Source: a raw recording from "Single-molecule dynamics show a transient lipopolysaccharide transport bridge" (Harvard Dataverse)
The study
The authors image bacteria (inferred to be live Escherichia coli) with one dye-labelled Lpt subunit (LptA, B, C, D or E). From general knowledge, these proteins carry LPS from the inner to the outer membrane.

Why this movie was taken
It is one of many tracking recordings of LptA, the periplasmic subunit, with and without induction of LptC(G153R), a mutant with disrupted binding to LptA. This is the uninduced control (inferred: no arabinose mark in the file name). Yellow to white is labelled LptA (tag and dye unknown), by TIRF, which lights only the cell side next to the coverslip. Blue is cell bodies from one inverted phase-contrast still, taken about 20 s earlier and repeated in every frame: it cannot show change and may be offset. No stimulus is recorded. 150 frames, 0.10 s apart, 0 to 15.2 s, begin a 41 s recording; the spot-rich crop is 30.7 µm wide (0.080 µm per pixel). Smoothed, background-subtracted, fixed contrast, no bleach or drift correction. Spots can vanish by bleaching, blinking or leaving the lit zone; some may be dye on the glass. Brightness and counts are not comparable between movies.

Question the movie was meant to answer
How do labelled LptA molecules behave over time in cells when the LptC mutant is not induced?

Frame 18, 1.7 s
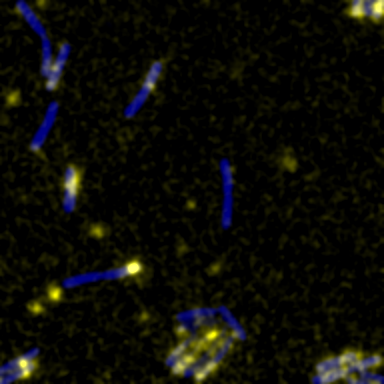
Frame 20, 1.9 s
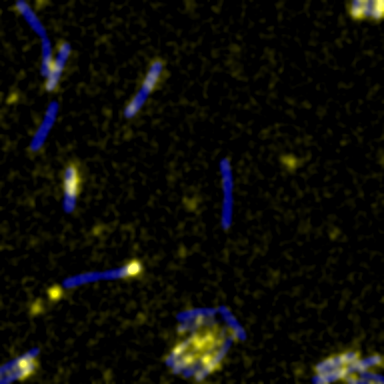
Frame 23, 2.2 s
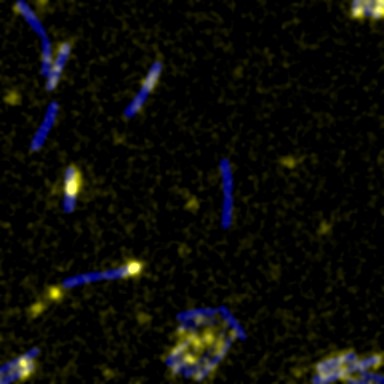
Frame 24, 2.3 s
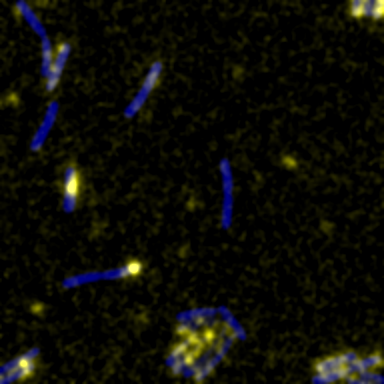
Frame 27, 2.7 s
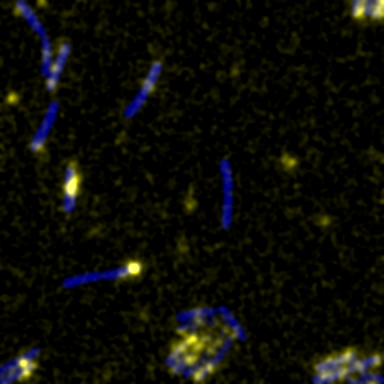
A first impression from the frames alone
LptA twice travels inward from a cell tip, in opposite directions, faster than a typical membrane protein but slowly enough to follow. Seen: a focus moves about 1.2 µm in 1 s away from the touching tip. Later, label near the opposite tip stays until about 4.5 s, then moves inward about 2 µm by 6.7 s, with a half-second gap. Net displacement squared over twice the time gives roughly 0.7-0.9 µm²/s, well above the 0.01-0.1 µm²/s cited in the notes for E. coli membrane proteins, yet free periplasmic LptA should blur. Inference: this may be an intermediate state, such as LptA on a lone LptC not yet in a full bridge, or LptA released from a polar site. I picked the longest runs, so the rate is biased upward, and the gap may join two molecules.

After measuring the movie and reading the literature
Two straight LptA runs, not clearly more than diffusion
In 1 of 29 bacterial rods two glowing LptA spots glide inward from opposite ends; their step sizes match slow diffusing spots in 8 of the other 28 rods, but they are straighter than diffusion alone easily gives, and two hand-picked runs cannot settle why.

LptA is a small periplasmic protein linking the inner-membrane LPS extractor, through LptC, to the outer membrane. The first reader saw two LptA foci glide inward from opposite ends of one rod and proposed an intermediate state. The test this needs, two-colour LptA and LptC, cannot be run here, and the mobility-state test has no power.

The runs are real: two in 1 of 29 rods. A kymograph shows two oblique streaks. Fits give 1.18 µm in 1.0 s for the first, and 2.5 µm in 2.7 s for the second only if a three-frame gap is bridged by hand. Neighbouring foci and a spot on the glass stay still, so drift is a poor explanation. The outline dips at about 4.2 µm, so these may be two daughters with one run in each. Each run starts at an outer pole, where inward is the only way to go.

The rate needs correcting. Net displacement of the longest runs inflates D; all steps give 0.15-0.18 µm²/s. Similar foci occur in 8 of 28 other rods and 4 of 5 other movies, including the one induced movie. Such values are not above membrane-protein mobility: a one-helix model protein moves at 0.4 µm²/s (PMC4276291). My tracker reads low and saturates near 0.43, so part of this agreement is the method's ceiling. That LptA rides on LptC is untested.

Straightness is the part that speaks against plain diffusion. A steady velocity near 1 µm/s is favoured before correction for selection (p 0.010-0.023 and 0.003-0.007), and no other window is as straight (0 of 276). Simulating the 15 tracks, a run like the first appears in 72% of trials, a joined second in 1.7%, both in 0.9%. Those thresholds were chosen after seeing the runs, and the second's later half alone shows no significant drift. Stitching two molecules, or directed motion, therefore remain live at about 20% and 17%.

Could processing create this? The kymograph averages across 7 pixels, cells are seen in projection and TIRF hides the far side, so motion around the cell is lost. Excerpting matters most: the runs were picked by eye, badly fitted frames were dropped, and early positions lie next to static foci. These can make a wandering path look straighter, but not create a moving spot.

The source paper could not be opened, so whether it shows such runs is unknown. Searches found no report of directed Lpt motion. What remains new is two straight runs of unknown cause.

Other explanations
1) Two or more molecules stitched into a run, or early positions blended with an adjacent static focus (about 20%, mainly T2). For: three frames with no spot above background; T2's halves differ in D (0.08 and 0.23, overlapping intervals); T1 begins about 0.5 µm from a static focus. Against: position after the gap continues the line; T1 has no gap. 2) Truly directed motion near 1 µm/s (about 17%). For: drift tests, step correlations, P(both by diffusion) 0.009, both runs in one rod; the tracker does recognise simulated 1 µm/s motion (98% of simulated movies). Against: hand-picked, n=2 in 1 of 29 rods, T2 joined by hand, none elsewhere, no motor of that speed in the periplasm known to me. 3) Stage drift, moving cell or blinking fixed dyes (about 4%): neighbouring foci and glass spot stationary, intermediate positions visited in order. 4) Free periplasmic LptA (about 4%): simulated D of 1-3 rarely gives such a track (3.3% and 0.7% of simulated movies). The reader's third state between held and free is not testable here: two components win by BIC in the uninduced set at a 0.48 µm link limit, the induced set prefers three (by 2 BIC units at 0.48 µm, 45-59 at wider limits), simulated three-state data were judged two-state, and the uninduced mobile D rises from 0.25 to 1.24 as the link limit widens.

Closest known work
Nearest opened: PMC4276291 (passages): a one-helix GFP membrane protein in E. coli at 0.4 ± 0.1 µm²/s by FRAP; same compartment scale and order of mobility, different protein and method. What is left as new: only two unusually straight LptA runs in one rod, cause untested. PMC10842706 (source, not openable): same recordings; runs not checked. PMC5147803 (opened passages): single-molecule TonB in E. coli, confined to a 0.27 µm radius, apparent D 5.4 µm²/s at millisecond scale; no micrometre runs in the passages read; differs in protein and outcome. PMC12594526 (opened passages): the type of membrane anchor changes RNase E diffusion; context. PMC11458178 (opened passages): cites the source only. PMC7237710 and PMC8727689 (search openings only): Lpt bridge assembly and stability, no mobility seen. Search for directed periplasmic or membrane motion found nothing matching.

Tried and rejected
Single-Gaussian tracking locked onto static foci; replaced by multi-Gaussian fits. Even then, some fits failed and were left out by eye (T1 frame 20; T2 frames 57-59, 69, 70), which favours smoothness. Third-state jump fits: underpowered and dependent on link limit. Shuffle test kept only against blinking. Some pooled mobile tracks may swap between static spots, so their flat MSD at long lags is not used as evidence of confinement, and makes 0 of 276 a weak contrast. Other tracks also show superlinear MSD (other4 frames 77-89, MSD4/MSD1 10.9; other7 frames 54-150, 9.5), but the first has lag-2 step correlation -0.83. First script failed on a missing module. My earlier draft said 31 rods and mobile tracks in 5 of 5 movies; the counts are 29 rods (25 with tracks of 7 or more points) and 4 of 5. Not run, because impossible here: two-colour LptA and LptC, other frame rates, the rest of the recording.

